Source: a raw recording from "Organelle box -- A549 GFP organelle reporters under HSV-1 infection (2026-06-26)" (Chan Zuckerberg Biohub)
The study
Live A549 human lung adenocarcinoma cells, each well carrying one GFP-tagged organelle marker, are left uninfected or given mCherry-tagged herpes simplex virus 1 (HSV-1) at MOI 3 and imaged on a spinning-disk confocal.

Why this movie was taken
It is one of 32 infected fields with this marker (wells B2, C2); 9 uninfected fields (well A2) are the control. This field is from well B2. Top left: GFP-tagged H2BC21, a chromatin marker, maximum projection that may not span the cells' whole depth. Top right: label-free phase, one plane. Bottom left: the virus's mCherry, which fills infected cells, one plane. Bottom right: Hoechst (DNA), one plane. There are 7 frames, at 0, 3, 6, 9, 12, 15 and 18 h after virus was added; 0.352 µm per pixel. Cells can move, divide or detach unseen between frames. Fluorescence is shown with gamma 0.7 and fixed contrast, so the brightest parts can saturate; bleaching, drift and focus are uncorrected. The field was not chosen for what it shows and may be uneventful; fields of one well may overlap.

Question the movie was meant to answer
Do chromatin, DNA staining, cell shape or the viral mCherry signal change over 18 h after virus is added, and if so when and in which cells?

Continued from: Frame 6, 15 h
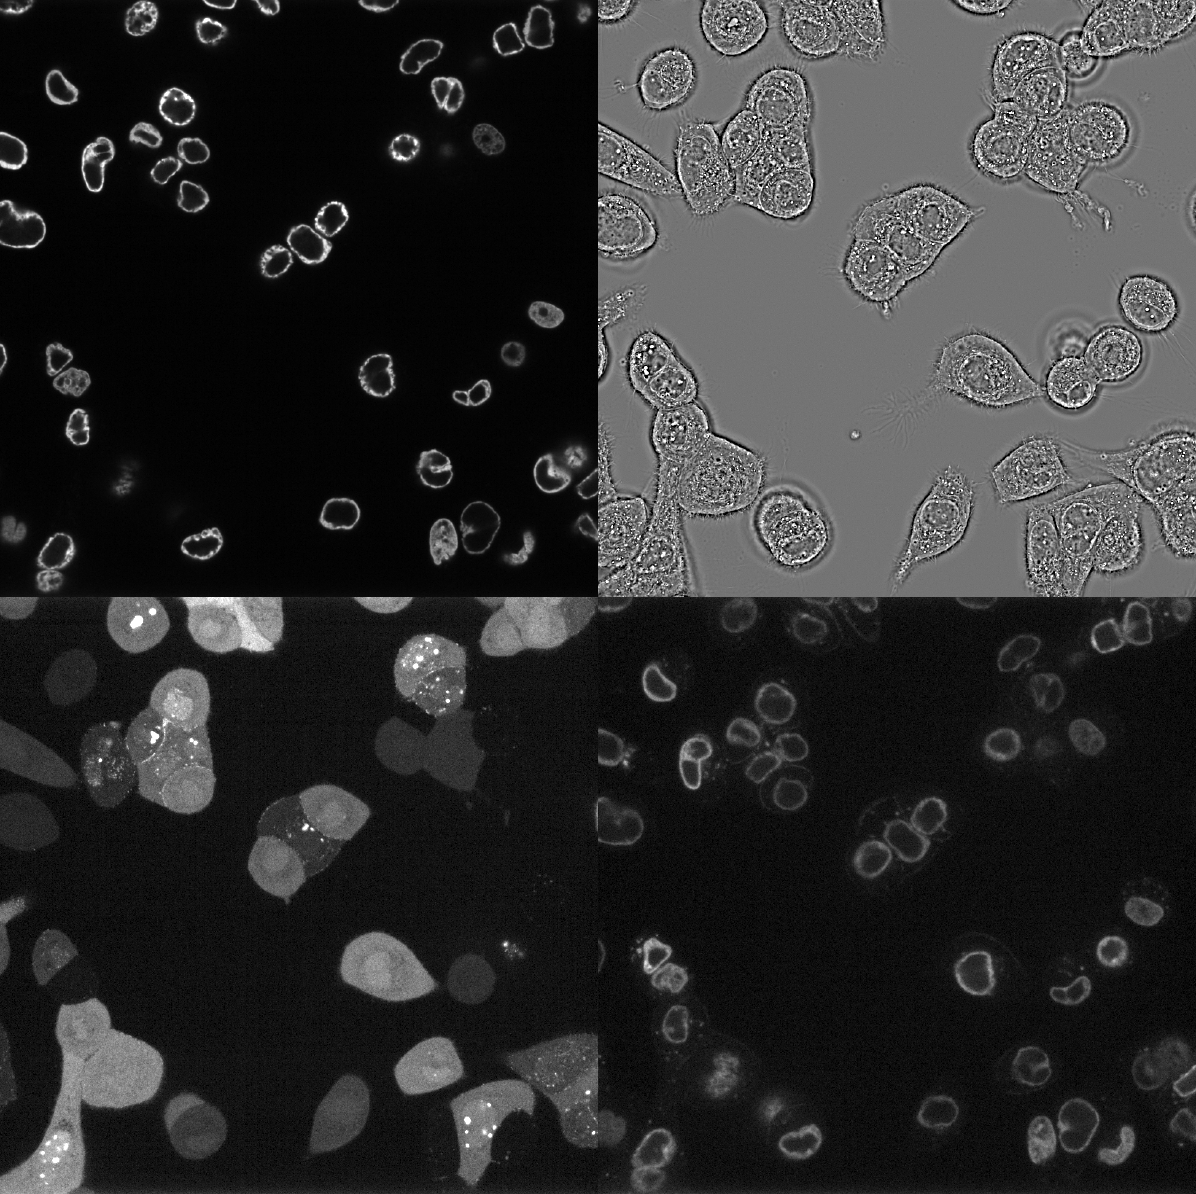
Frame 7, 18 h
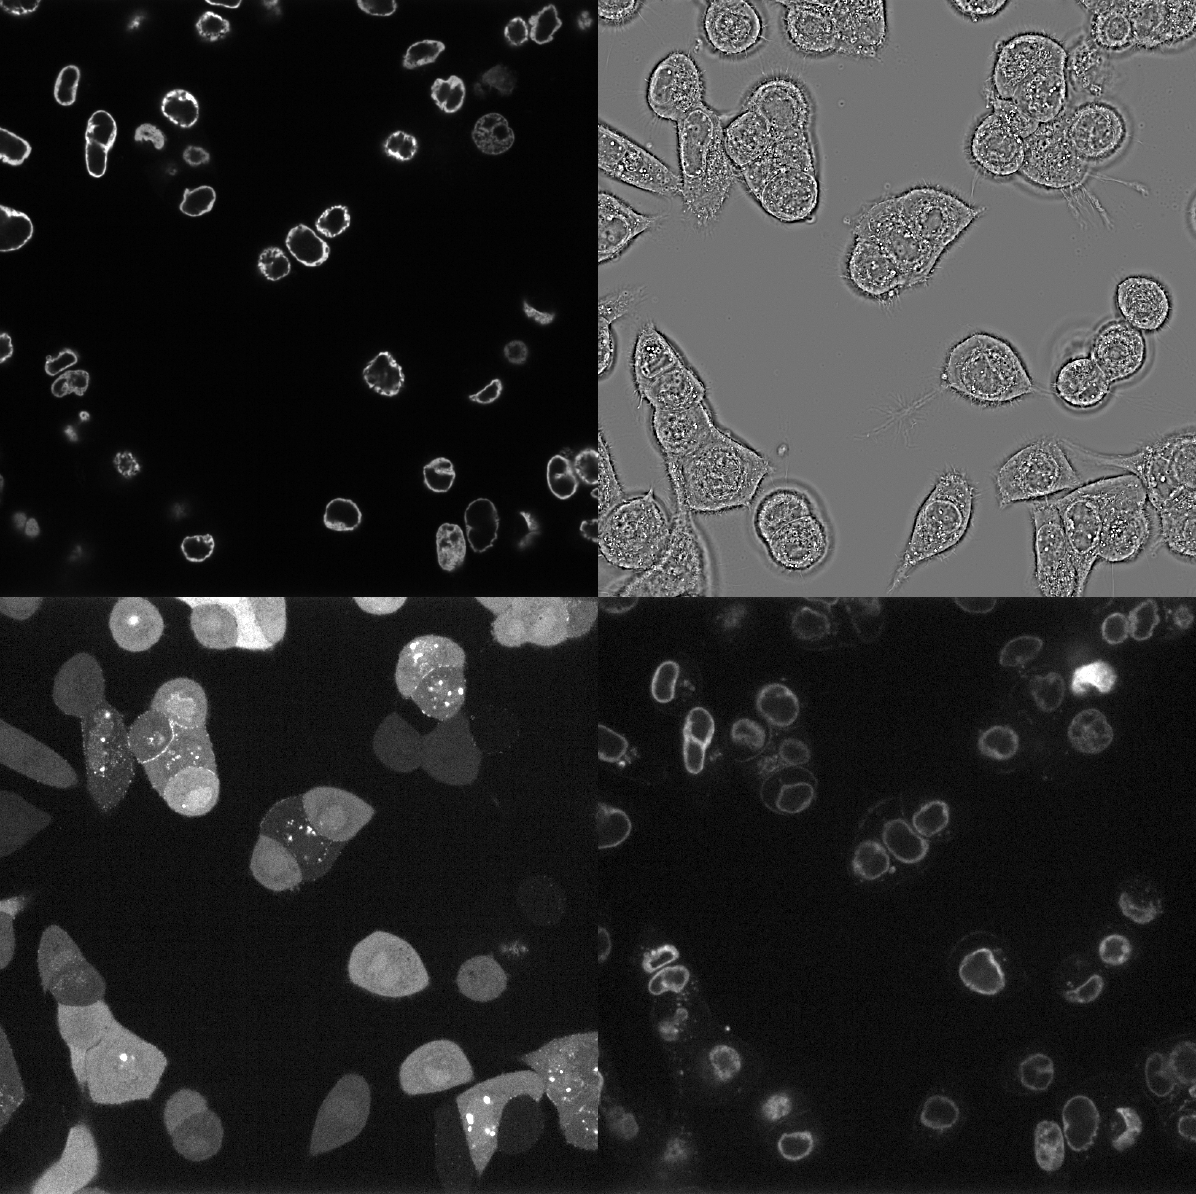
The last cells to respond are now joining the infection, while one cell appears to have died. The right-hand cell that rounded with its mesh intact now has H2BC21 and Hoechst pushed into a crescent and very faint mCherry, so its rounding probably preceded detectable infection. The lower cell of the left pair, faintly positive at 15 h, now contains much more mCherry around merged-looking cavities. At lower right, the crescent nucleus's cell has gained reporter, and the meshed holdout shows faint mCherry too. A rounded cell in the upper-right cluster likewise has very faint mCherry while its chromatin is still a coarse mesh with enlarged holes. In these two cells, detectable reporter preceded full chromatin displacement.

Near the upper-right cluster, a small cell rounded since 0 h has collapsed into a granular remnant with intense Hoechst and weak H2BC21, suggesting a condensed nucleus and leaky membrane. It had no clear mCherry, so viral killing is unproven.

In established infections, reporter has intensified in the nucleus of the upper-left cluster's bottom cell, and the isolated cell's chromatin rim has become more uneven. Most cells remain attached, so widespread lysis has not begun by 18 h.

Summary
HSV-1 takes over the nucleus of each A549 cell. Its genomes probably build replication compartments that push host chromatin to the rim, while viral gene expression fills the cell with mCherry. At 0 h nuclei were finely meshed and no cell made reporter. By 3 h some cells had rounded or retracted, several nuclei had larger cavities, and a few cells, including two in the central cluster, held a trace of mCherry. By 6 h H2BC21 and Hoechst formed matching rims in a subset, and about a third of nuclei lay in mCherry-positive cells. A second wave at 9 h raised that to about two thirds. From 12 to 15 h cavities merged, expression rose and later cells joined. mCherry was brighter over some nuclei from 9 h, most strongly by 15–18 h. By 18 h most nuclei were rimmed or crescent-shaped, nearly all cells had reporter, and most were still attached. The spread in timing probably reflects differences in viral dose, entry time and cell state, and perhaps spread between cells; in other work, onset varies by more than 3 h even at MOI 5 (PMC5671993). The compartments are inferred, since no viral DNA or replication protein is labelled.

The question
Yes, all four changed. Chromatin cavities grew from 3 h and became rims at 6–9 h, followed by Hoechst, so DNA moved with its histones. Hoechst also dimmed by half by 3 h; uninfected fields dimmed too, but more gradually, so bleaching or dye loss probably explains only part. mCherry was barely detectable in a few cells at 3 h, clear in a subset at 6 h and in most at 9 h, then rose to 18 h, slowing after 15 h. Chromatin often moved before strong reporter, but from 6 h rimmed nuclei almost always had at least faint signal; a lower-right and an upper-right cell gained faint mCherry while still meshed. Cells rounded and retracted from 3 h, but some did so without reporter and two appeared to re-spread. In two uninfected fields cells stayed mostly spread, kept dividing and formed no rims or mCherry, whereas no clear mitosis was seen here. That ties rims and reporter to infection and makes it the likely main cause of rounding, though its cause in reporter-negative cells is open. Timing is clear to within 3 h.

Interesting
1. The central cluster's middle cell kept a complete chromatin rim from 9 h, yet its mCherry stayed weak and punctate to 18 h. A right-hand cell, rounded from 0 h, became similar later. Reporter could be lost, silenced or degraded while replication continues. The mismatch is clear, the explanation a guess. Staining for ICP8, late proteins and LAMP1, with reporter sequencing, would test it.

2. mCherry was about a quarter brighter over the nucleus than in the cytoplasm in two central-cluster cells from 9 h, and nearly one and a half times as bright in two upper-left cells by 15–18 h. It may fill chromatin-cleared space, be retained there, or reflect cell thickness in one plane. I am fairly sure of the pattern. Z-stacks, photobleaching and a second inert fluorescent protein would separate these.

3. The central cluster's lower nucleus shrank after 9 h and its smooth rim became clumpy; the isolated cell's rim also grew uneven by 18 h. In other work, gaps in marginal chromatin often contain capsids and may let them reach the envelope (PMC5378911). That link is tentative here; labelled capsids and lamins, with egress mutants, would test it.

